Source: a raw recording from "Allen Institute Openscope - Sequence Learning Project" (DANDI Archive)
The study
Head-fixed mice on a running wheel passively watch three 2 s natural movie clips (A, B, C) while a multi-plane two-photon microscope images four visual cortical areas at two depths each. Random-order sessions come before and after training on the fixed sequence A-B-C. The collection was made to ask whether cortical neurons come to predict a learned sequence, and whether this is common to several areas.

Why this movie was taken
It is one excerpt of many, not chosen for its content, 10 min into a random-order session; 2 earlier training sessions are on record. Awake female mouse, 109 days, Cux2-CreERT2;Camk2a-tTA;Ai93; anteromedial visual cortex (AM), 259 µm deep. GCaMP6f in upper-layer excitatory neurons brightens when a cell fires. Left: fluorescence. Right: dF/F against each pixel's median in this clip, black 0% to white +42%; flickering speckle is noise. 142 frames, about 0.42 s apart, each averaging 4 raw frames; 1.21 µm per pixel. Motion-corrected, smoothed; no bleaching correction. Stimuli change every 2 s, back to back; grey (blank screen) starts at 6.8, 24.8, 28.8, 34.8 and 56.9 s, clips otherwise. Recorded running speed is 0 cm/s throughout.

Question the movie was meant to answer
Does fluorescence in this field change over the minute, where and when, and does any change relate to clip or grey-screen onsets?

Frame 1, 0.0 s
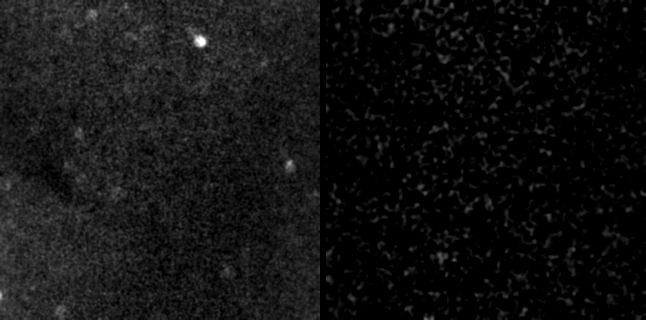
Excitatory neurons of the anteromedial visual area, about 259 µm down in the upper layers, receive visual drive from primary visual cortex and thalamus, along with feedback and local input shaped by inhibitory interneurons. When such a neuron spikes, calcium enters through voltage-gated channels and binds GCaMP6f. The cell then brightens within tens to hundreds of milliseconds and dims over several hundred more as calcium is cleared, so one frame here blends several spikes. In mouse visual cortex generally, firing is sparse and each neuron prefers particular features. The recording asks whether clips or grey screens recruit cells in this mouse, which has already had training sessions; stationary running removes one common source of gain change, though arousal can still vary.

At the start, the network is quiet at this sensitivity: dF/F shows only scattered speckle, with no convincing cell-sized rise. One soma is very bright yet has no matching dF/F signal, so it sits near its own median; steady high calcium or heavy indicator load could explain that, and brightness alone does not mean it is firing now. A few fainter somata stand out from diffuse neuropil, while most neurons, resting with little calcium, are probably invisible. The dark oblique band is probably a blood vessel or its shadow.

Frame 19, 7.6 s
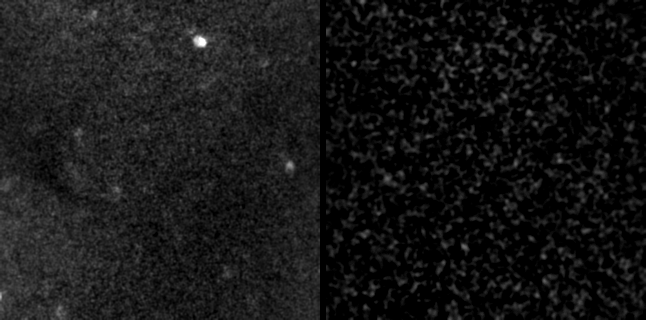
Individual neurons fire one after another during the clips, while most of the population stays silent. Beside the moderately bright soma near the lateral edge of the field, a previously dim neighbour starts to rise by 1.7 s, peaks at 2.9 s and has mostly faded by 3.8 s. A second soma, far across the field, jumps at 3.8 s, is re-excited at 4.6 s and stays weakly raised until about 5.9 s. A border soma at 2.9 s and a cell in the lower field at 4.2 s add one brief burst each, and two more are weakly up at 6.7 s, just before grey. The first two neurons stay active for about 2 s, longer than one brief burst, so each probably spiked repeatedly.

The clips starting at 0.8 and 2.8 s are the same one, C, yet different cells fire in them. Stimulus preference alone therefore does not explain the hand-over; variable responses or spontaneous firing must contribute. At 7.6 s, 0.8 s into grey, no soma-sized rise is evident.

The diffuse signal also steps up at each stimulus change. It rises by nearly as much inside the dark vessel-like band as in the tissue around it, so it is probably mostly screen light reaching the detector rather than activity of the neuropil.

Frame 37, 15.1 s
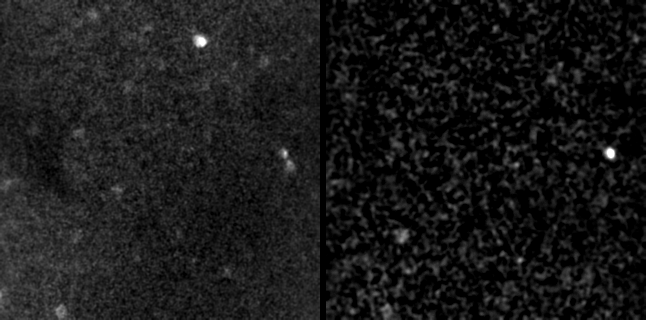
Sparse firing continues, and the neuron that fired in the first clip appears to be active again. The population is still quiet at 8.8 s, as grey ends. During clip B, a soma at one field border is strongly active at 10.1 s, about 1.3 s after onset, and nearly dim by 11.3 s. By then, 0.5 s into clip A, a different border neuron is bright, and it is gone within a frame or two. Several other somata brighten weakly at 14.3 s. These brief transients fit short bursts followed by calcium clearance.

At 15.1 s the previously active neighbour of the moderately bright soma is strongly up. It is already slightly raised at 14.7 s, just before the clip changes, so the new clip may not have started it. This clip is B, whereas its earlier rise came during C, so the two events do not point to one preferred clip.

Diffuse signal is low through most of clip A, at 11.3–12.6 s, and high during both presentations of clip B, from about 9.2 and 13.4 s. The swings are almost as large in the vessel-like band as in tissue, so the different brightness of the clips on the screen explains them better than neuropil activity, blood volume or movement.

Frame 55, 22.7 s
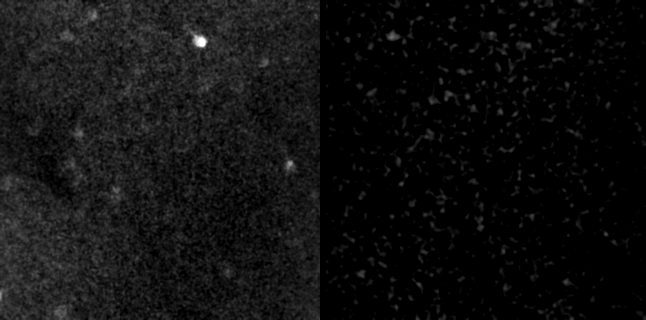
Several neurons now fire close together in time, the broadest recruitment so far, though most of the population stays silent. During clip B, a border soma fires strongly from 15.6 s and others join it, so that four separated somata are clearly raised at 16.4 s; one of them peaks at 16.8 s. The neighbour of the moderately bright soma, active early in the same clip, is back at baseline. By 17.7 s the four have faded, two leaving weak residual signal, as expected when calcium clears after brief bursts. Different cells active early and late in one clip could reflect its changing content, but shared local input or chance overlap would look the same.

Three other somata flash at 18.5 s, late in clip A. The recurrent neuron fires again at 19.3 s, 0.5 s after clip C begins, beside a second lateral cell, and once more weakly at 20.2 s. Its first rise was also during C, but the C at 2.8 s began with it already firing and the rise at 15.1 s straddled a change to B, so a clip response remains unproven. At 21.4 s, 0.6 s into clip A, a soma beside the persistently bright cell is strongly active and another is weakly so. By 22.7 s both are near baseline, while the persistently bright cell stays steady throughout.

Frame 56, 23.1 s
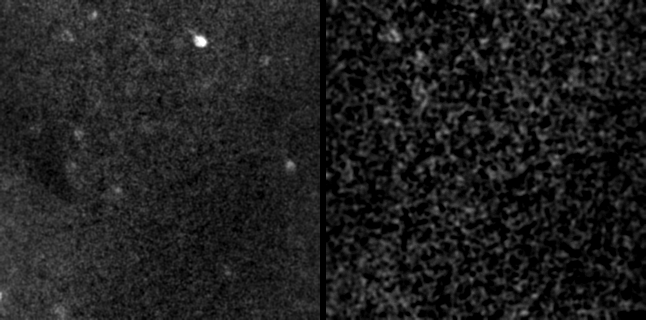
No neuron starts a strong burst here; one upper-field soma is only faintly raised, and was already so just before the change to clip C at 22.8 s. What changes is the diffuse signal, which rises across the whole field within one 0.42 s step, about 0.3 s after that change. dF/F becomes a dense, low mottling, and the persistently bright cell stays steady.

Neuropil, the mesh of dendrites and axons between somata, can respond strongly and coherently to visual stimuli in mouse V1 (PMC5519560), and would be expected to brighten most where labelled processes are dense. Here the vessel-like band rises about as much as the tissue around it (51 units, against 42 in dim and 62 in bright tissue). An added, nearly uniform light level fits that better, most likely from the screen, with room for only a small neuropil share.

Axial movement of the brain is not needed: somata and the vessel keep their positions within about 0.4 µm and their contrast to within about 6%. Softer-looking outlines come from the raised, noisier background.

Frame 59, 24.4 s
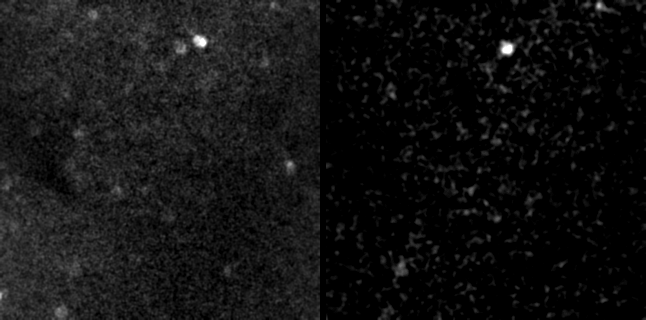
Individual neurons fire as the field-wide rise subsides. The upper-field soma that was faintly raised from 22.3 s peaks at 23.5 s and is gone by 24.0 s. By 24.0 s, 1.2 s into clip C, a soma beside the persistently bright cell is strongly up and stays so at 24.4 s, suggesting continued spiking or a larger calcium load. It is either the cell active at 21.4 s during clip A or an immediate neighbour, since the two centres lie only about 4–6 µm apart. A border soma also peaks at 24.0 s and is already weakening, and a larger ring-like cell is visible at 24.0 s, probably a brief somatic transient.

The diffuse signal stays high at 23.5 s, then drops to sparse speckle by 24.4 s, by the same amount in the vessel-like band as in tissue. This is the light level falling during clip C rather than neuropil calcium clearing. Somata keep their sharpness, so nothing shows the tissue moving. Grey begins only at 24.8 s and cannot explain the fall.

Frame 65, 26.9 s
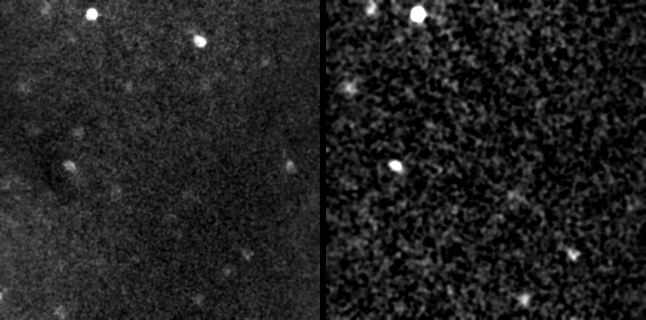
During the grey screen that began at 24.8 s, neurons join in one by one, giving the broadest recruitment so far. The soma beside the persistently bright cell drops to near baseline by 24.8 s, so its firing probably stopped. A mid-field soma, also weakly active just before the 6.8 s grey, is already up then, too early to credit to grey, and fades by about 26.1 s. Another soma switches on at 25.6 s and stays strong through 26.9 s, outlasting a single brief burst and suggesting repeated spiking. The vessel-side soma climbs from a faint signal at 24.8 s to a strong one by 26.5 s, probably as its firing increases. By 26.5 s four more are up, one having begun weakly at 25.6 s, all before grey ends at about 26.8 s.

Offset or grey-driven firing could explain this, as could spontaneous activity or arousal; the 6.8 s grey showed nothing similar. The staggered onsets and the steady persistently bright cell make displacement an unlikely cause. Diffuse signal climbs gradually from the dim end of clip C to an intermediate level, close to that of the first grey, as expected if it mostly follows screen brightness.

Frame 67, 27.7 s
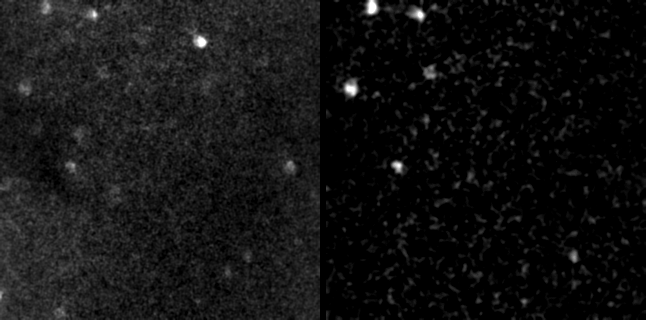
Active neurons turn over as clip A replaces grey at about 26.8 s: those that fired during grey dim while others strengthen. The soma strong since 25.6 s and the vessel-side soma both stay high at 27.3 s, then weaken by 27.7 s, and one of the smaller active somata falls to baseline, as expected when spiking slows and calcium clears. Two somata near the field borders, already weakly up at 26.9 s, become strong by 27.3 s and stay so. Because they had begun by the time the clip started, its onset cannot be the whole cause, though it may have added spikes. One further soma appears only at 27.3 s, 0.5 s into the clip, and is fading by 27.7 s; it is the only candidate onset response.

Diffuse signal peaks right at the change and falls sharply by 27.7 s. Earlier presentations of clip A also gave a brief early peak and then a low level, so this is the pattern of clip A rather than a failed onset response. The vessel-like band falls as much as the tissue, which points to screen light rather than neuropil.

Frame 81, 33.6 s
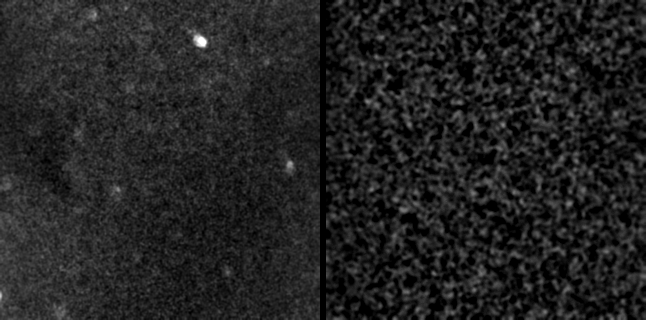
The network returns to sparse firing, with one neuron dominating the next grey screen. The two border somata fade almost to baseline by 28.6 s, still within the clip, but the vessel-side soma remains strong, so its dimming at 27.7 s was not the end of its activity; it probably kept spiking before fading by 29.8 s.

Grey starts at 28.8 s. At 29.4 s the recurrent lateral neuron fires again, this time on a blank screen, which weakens the idea that one clip drives it. By 29.8 s a soma that had been quiet at 28.6 s is strongly active, with a few others weakly up. It stays bright through 31.5 s, past the return of clip A, flickers again at 32.4 s and is nearly dim by 32.8 s, implying repeated spiking. Grey may have recruited it, but the broad recruitment of the 24.8 s grey does not recur, and spontaneous firing would look the same.

Diffuse signal sits at an intermediate level during grey, is low late in clip A at 31.5–32.8 s, and jumps to a high level by 33.6 s in clip B. The same levels accompanied grey, A and B before, and the vessel-like band jumps almost as much as the tissue, so screen brightness is the likelier source.

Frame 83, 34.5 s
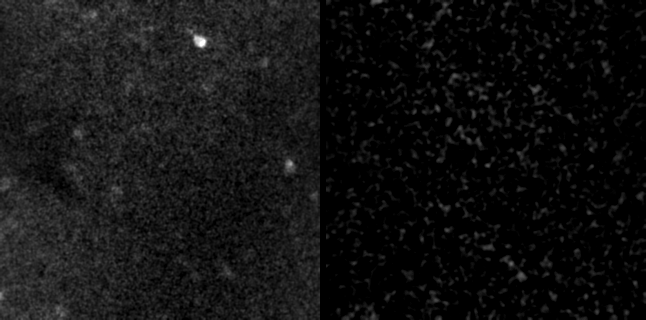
No neuron fires strongly here; the field-wide signal subsides while clip B, on since 32.8 s, is still playing. Diffuse dF/F drops in two steps, to intermediate at 34.0 s and sparse speckle by 34.5 s. Grey begins only at 34.8 s, so it is not the cause. Earlier presentations of B also gave a high level that faded before the clip ended, and the vessel-like band dims along with the tissue, so the screen darkening within the clip probably accounts for most of this.

The somata and the band keep their positions; small differences in crispness are within frame noise and do not show axial movement. At 34.0 s a small soma near the lateral border and a patch in the upper field look faintly raised, but both are gone by 34.5 s and barely exceed the speckle, so I would not call them firing. This near-silence during a clip shows how sparse detectable firing is, although isolated spikes often go unseen in GCaMP6f population imaging (PMC8060029).

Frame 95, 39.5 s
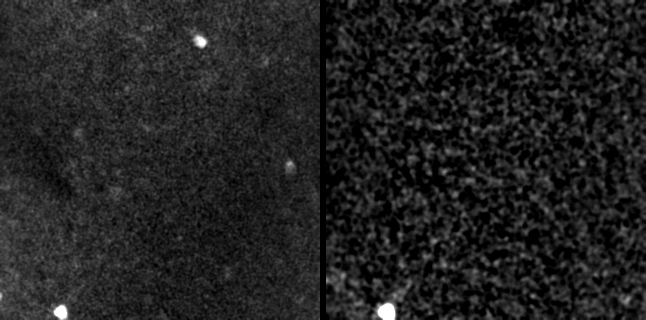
The network stays almost silent through another grey screen and the clip after it, then one neuron fires strongly. Grey starts at 34.8 s, and only one or two somata look weakly raised at 34.9–35.3 s, gone by 36.1 s. This weakens the idea that grey reliably recruits cells, as it seemed to after 24.8 s. At 36.6 s, just before grey ends, two somata brighten: the one that dominated the previous grey screen and one in mid-field toward the vessel-like band. Both are still slightly up at 37.0–37.4 s and back at baseline by 37.8 s; because they began during grey, clip C at 36.8 s cannot have started them.

A border soma that was near baseline at 38.7 s begins to rise at 39.1 s, 0.3 s into clip B, and is intensely bright at 39.5 s, probably from a burst of spikes. A faint streak leaving it may be a dendrite filling with calcium. It is the cell that fired at 11.3 s, 0.5 s into clip A, so both bursts came soon after an onset but not of the same clip; coincidence with spontaneous firing is not excluded.

Diffuse signal goes from low at 38.7 s to high field-wide at 39.5 s, the pattern of earlier B clips, and the vessel-like band rises as well, so screen light probably dominates.

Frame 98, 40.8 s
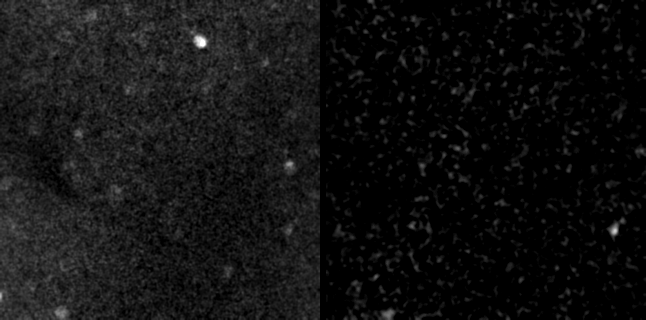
The strongly active border neuron stops bursting, and its calcium clears while the same clip is still playing. Its soma is intense at 39.5 s, still strong at 39.9 s, weak by 40.3 s, and only faintly raised at 40.8 s. That fall, within about a second, fits GCaMP6f decay after one burst rather than sustained spiking; the possible dendritic streak is already gone by 39.9 s.

Another neuron near the lateral border becomes moderately active at 40.8 s, having been near baseline at 40.3 s; it also fired briefly at 19.3 s. The next clip starts only at about 40.9 s, so there was too little time for it to be a likely cause.

Diffuse signal declines stepwise to sparse speckle as clip B runs out, as in its earlier presentations and well before any grey screen. The vessel-like band dims nearly as much as the tissue, so this is probably the screen darkening rather than neuropil calcium clearing. The persistently bright cell stays steady.

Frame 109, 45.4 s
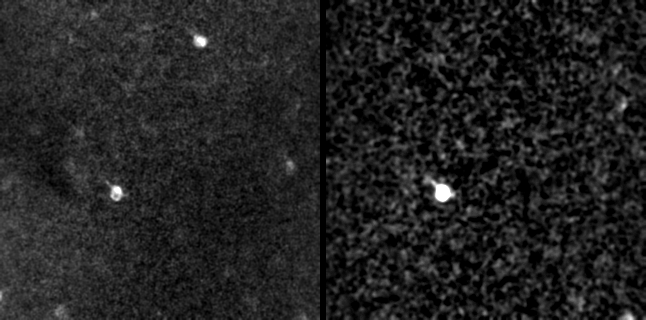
One neuron in mid-field, on the side of the dark vessel-like band, now fires far more strongly than its neighbours. It is at baseline at 43.7 s, bright by 44.1 s and intense at 44.6 s. The change to clip B at 44.9 s therefore cannot have started it; the rise comes 0.8–1.3 s into clip A. It dips at 45.0 s and is intense again at 45.4 s, so it probably fired at least two bursts, the second possibly helped by the new clip. It is the cell weakly active at 36.6 s. Its ring-shaped fluorescence fits cytosolic GCaMP6f surrounding a nucleus that largely excludes it.

Before this, the lateral neuron fades by 41.6 s and the network is nearly silent through 42.4–42.9 s. Two somata flash at 43.3 s, and at 43.7–44.1 s the mid-field soma that had been active at 3.8–5.9 s fires again. Different small groups thus take turns within one clip.

At 45.4 s a short process, probably a proximal dendrite, stands out from the active soma; backpropagating spikes could load it with calcium. Diffuse signal jumps field-wide at the same time, but equally in the vessel-like band, as when clip B was shown before, so it is probably screen light and not neuropil firing with the cell.

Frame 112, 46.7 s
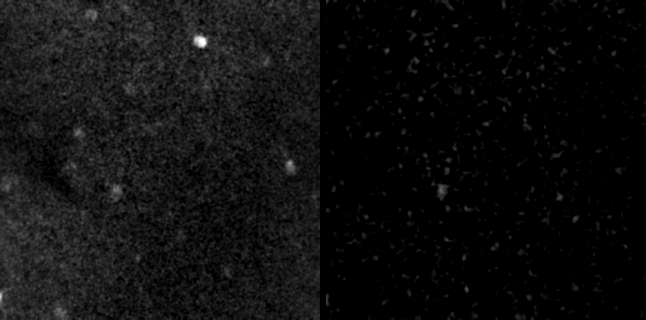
The strongly active ring-like neuron stops firing and its calcium clears while clip B, on since 44.9 s, is still playing. Its soma remains intense and ring-like at 45.8 s, probably from spiking that continued into this clip, then falls to a smaller strong signal by 46.2 s and a faint one by 46.7 s. The next change comes only at about 46.9 s, so it cannot have ended the activity. The putative dendrite is already fainter at 45.8 s and gone by 46.2 s; thin processes generally clear calcium faster than somata.

Diffuse signal also declines stepwise to sparse speckle. The elevations at 33.6, 39.5 and 45.4 s all belong to clip B, whereas the low level at 31.5 s belongs to clip A, so the difference between them follows what is on the screen. The vessel-like band dims with the tissue, which fits stray light and leaves little for neuropil to explain. No new neuron clearly fires.

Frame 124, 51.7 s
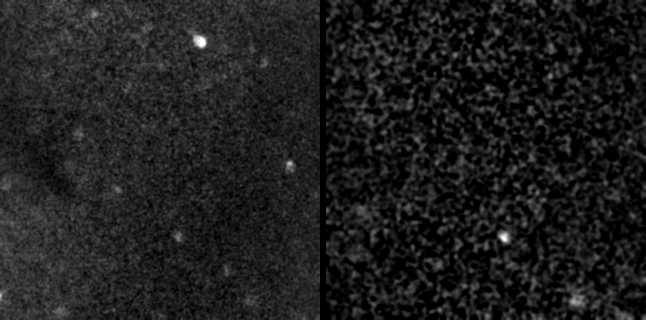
Sparse firing continues under uninterrupted clips, with different neurons taking turns. At 47.5 s only a border soma is weakly up, and it is gone by 48.3 s. At 49.2 s, 0.3 s into clip C, a soma next to the persistently bright cell is active, along with a mid-field and a corner soma. This is not the neighbour seen at 21.4 and 24.0 s, which lies on another side of the bright cell about 30 µm away, so it adds a further cell rather than a repeat. All have faded by 50.0 s, fitting brief bursts. At 51.7 s, 0.8 s into clip B, a soma that also fired at 4.2 and 16.0 s is active again, and another is weakly so. Its activity at 16.0 s was in B too, but that at 4.2 s was in C, so its preference is unclear.

Diffuse signal is raised at 47.5, 49.2 and 51.7 s, each 0.3–0.8 s after a clip change, and low between. The time course differs by clip: C peaks within about half a second, B later and higher. It changes nearly as much in the vessel-like band as in tissue, so screen light is a better account than clip-linked neuropil input.

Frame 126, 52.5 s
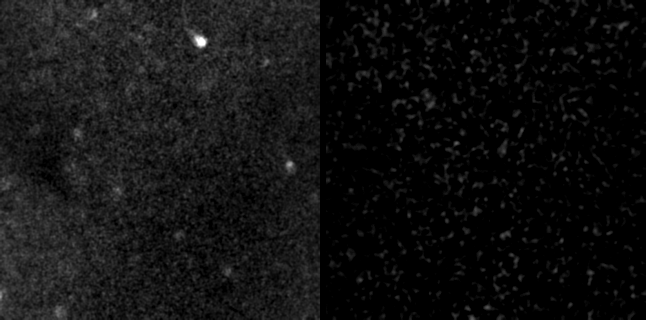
The two neurons active at 51.7 s stop firing and clear their calcium while the same clip plays on. The stronger soma falls to a moderate signal at 52.1 s and is lost in speckle by 52.5 s; the weaker one is barely raised at 52.1 s, then gone. This fits decay after brief bursts, and no new neuron clearly fires.

Diffuse signal steps down to sparse speckle over the same 0.8 s, reaching its low 1.6 s into clip B. The elevations at 33.6, 39.5 and 45.4 s, also in B, subsided at the same stage of the clip, so the rise and fall repeats with the clip itself. Neuropil driven by the clip would repeat too, but it should leave the vessel-like band behind; that band dims almost as much as the tissue, so most of the signal is probably light from the screen. Movement is not supported, because the persistently bright cell and its thin process vary in visibility without following the diffuse signal.

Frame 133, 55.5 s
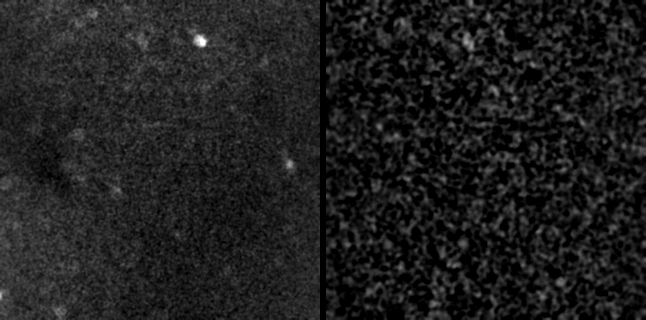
Two neurons fire around the change to clip C at 52.9 s. A mid-field soma, the one active at 51.7 s, is clearly up again by 53.0 s, only about 0.1 s into the clip; a second, the ring-like cell that fired strongly from 44.1 s, is weakly up and stays so to 54.2 s. Both are near baseline by 54.6 s, fitting brief spiking and calcium clearance. The mid-field cell was still faintly active just before the change, and so short a delay leaves little time for a visual response, so the new clip probably prolonged or merely overlapped their firing.

Diffuse signal peaks at 53.4–53.8 s, is sparse at 54.6 and 55.1 s, then jumps field-wide at 55.5 s, 0.6 s into clip B. Each rise follows the course shown by earlier presentations of the same clip and includes the vessel-like band, as screen light would. A faint patch in the upper field, raised at 53.4 and 55.5 s, is too weak to call firing.

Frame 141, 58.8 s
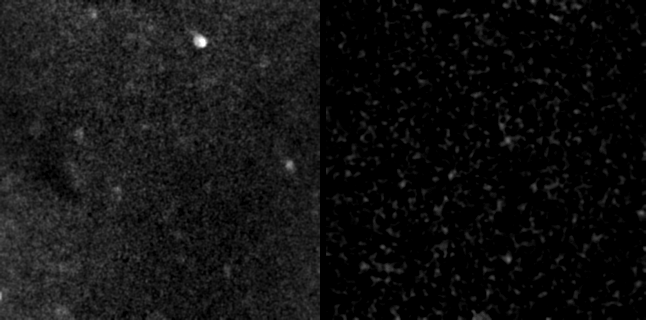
Neurons hand over activity across the clip-to-grey change. The mid-field soma of the last two clips fires strongly at 56.3–56.7 s, joined by a border soma at 56.7 s, just before grey starts at 56.9 s, so late content of clip B or spontaneous firing could explain them, but grey cannot. By 57.2 s the border cell is near baseline and the other weak, a fall that fits GCaMP6f decay after brief bursts. Two other somata, near different borders, are then faintly up. By 57.6 s both are strong and two more are moderately raised. Residual signal at 58.4 s is nearly gone by 58.8 s.

This resembles the 24.8 s grey more than the quiet 6.8 and 34.8 s ones, so grey or clip-offset recruitment is possible but inconsistent.

Diffuse signal falls by 56.7 s as the clip ends, returns at 57.2 s to the intermediate level of earlier grey screens, stays nearly level until about 58 s and is sparse by 58.8 s. The change into grey is as large in the vessel-like band (23 units) as in tissue (20–22), so it probably reports the blank screen's brightness and not a neuropil response to clip offset.

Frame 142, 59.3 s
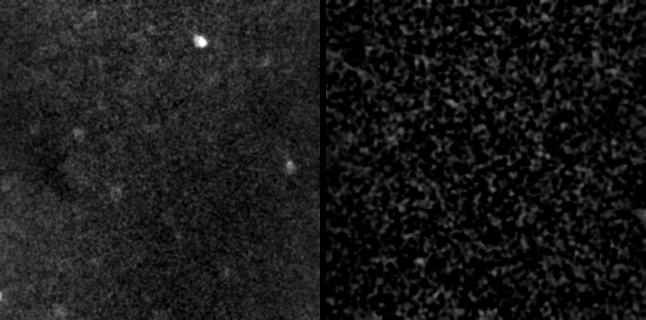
The population is silent at this sensitivity as clip B replaces grey at about 58.9 s: no soma rises beyond the noise, and the residual signals left from the grey screen are gone, as expected once calcium clears. Diffuse signal rises across the field within one 0.42 s step, about 0.4 s after the change. It rises in the vessel-like band by as much as in tissue, as in earlier B clips, so screen light is the likeliest source. The persistently bright cell's soma stays steady; its thin process looks fainter, but it has varied in this way without relation to the diffuse level, so this does not show movement.

Over the minute, somatic firing has been sparse. Onsets of activity were spread about evenly through the 2 s stimuli, and no neuron answered every presentation of a clip. The repeatable link to screen changes lies in the diffuse signal, which should not be read as neuropil activity. Clips came in random order, and the single A-B-C run at 42.9–48.9 s brought no distinctive response, so the minute cannot test sequence prediction.

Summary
Upper-layer excitatory neurons in AM combine visual, feedback and local input under inhibition. Spiking admits calcium, which GCaMP6f reports, and fluorescence decays as calcium clears. Over this minute detectable firing was sparse and passed between neurons. Most bursts faded within about a second. Isolated spikes were probably missed: in such mice only a minority of one- and two-spike events are detected under population-imaging conditions (PMC8060029). Some cells recurred: the lateral neighbour at 2.9, 15.1, 19.3 and 29.4 s; one border soma at 11.3 and 39.5 s; and a mid-field soma at 4.2, 16.0, 51.7–53.8 and 56.3 s. Others stayed active longer, such as one soma from 25.6 to 27.7 s, another from 29.8 to 32.4 s, and a ring-like cell from 44.1 to 46.2 s. Recruitment was broadest at 26.5–27.3 s, late in grey and into the next clip; smaller groups were active at 16.4 and 57.6 s. Near-silence came at 0.0, 34.5 and 42.4–42.9 s. The diffuse signal rose and fell with the screen, but nearly as much inside the dark vessel-like band as in tissue, so it is probably mostly stray screen light. Somata and vessel kept their positions and sharpness, so movement explains little.

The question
Yes, fluorescence changes, in two separate ways. Localized, soma-sized transients (24.4, 39.5, 44.6, 51.7 s) show firing in different neurons at different times. Their onsets fell about evenly through the 2 s stimuli, with no preferred delay. Grey screens brought activity after 24.8 and 56.9 s, some after 28.8 s, but almost none after 6.8 s or early in the 34.8 s grey; on average they did not clearly recruit more cells than clips. The recurrent neurons fired in different clips, and sometimes in grey, without answering every presentation of any one.

The diffuse signal is locked to the stimulus: each clip has its own time course (C peaks within half a second, A peaks at once and falls, B peaks at about 0.7 s and stays high longer, grey is roughly level), and stimulus and time within it account for about 78% of its variance. Because the rise is nearly uniform, vessel included, it cannot be taken as a neural response. Clips came in random order with one A-B-C run (42.9–48.9 s), so sequence prediction is untestable here.

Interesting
1. The strongest stimulus-locked signal is probably not neural. It adds almost the same amount to dim tissue, bright tissue and vessel, whereas neuropil calcium should scale with labelling. A small neuropil share, or a neuropil signal blurred into the vessel from other depths, remains possible. Confidence is high that it follows the screen, fairly high that it is mostly light. Record with the laser shuttered while the clips play, or with the screen covered.

2. During the 24.8 s grey, several neurons became active at staggered times, some staying active for over a second. This could reflect offset responses, release from inhibition, or spontaneous network activity. I am confident of the activity, not of its cause. Compare many grey periods with time-shuffled controls and pupil size.

3. One soma is persistently bright with no clear transient. Indicator overload, poor health or sustained high calcium could explain it; confidence in any one is low. Track it across days, check for nuclear GCaMP filling, and make a targeted electrical recording.

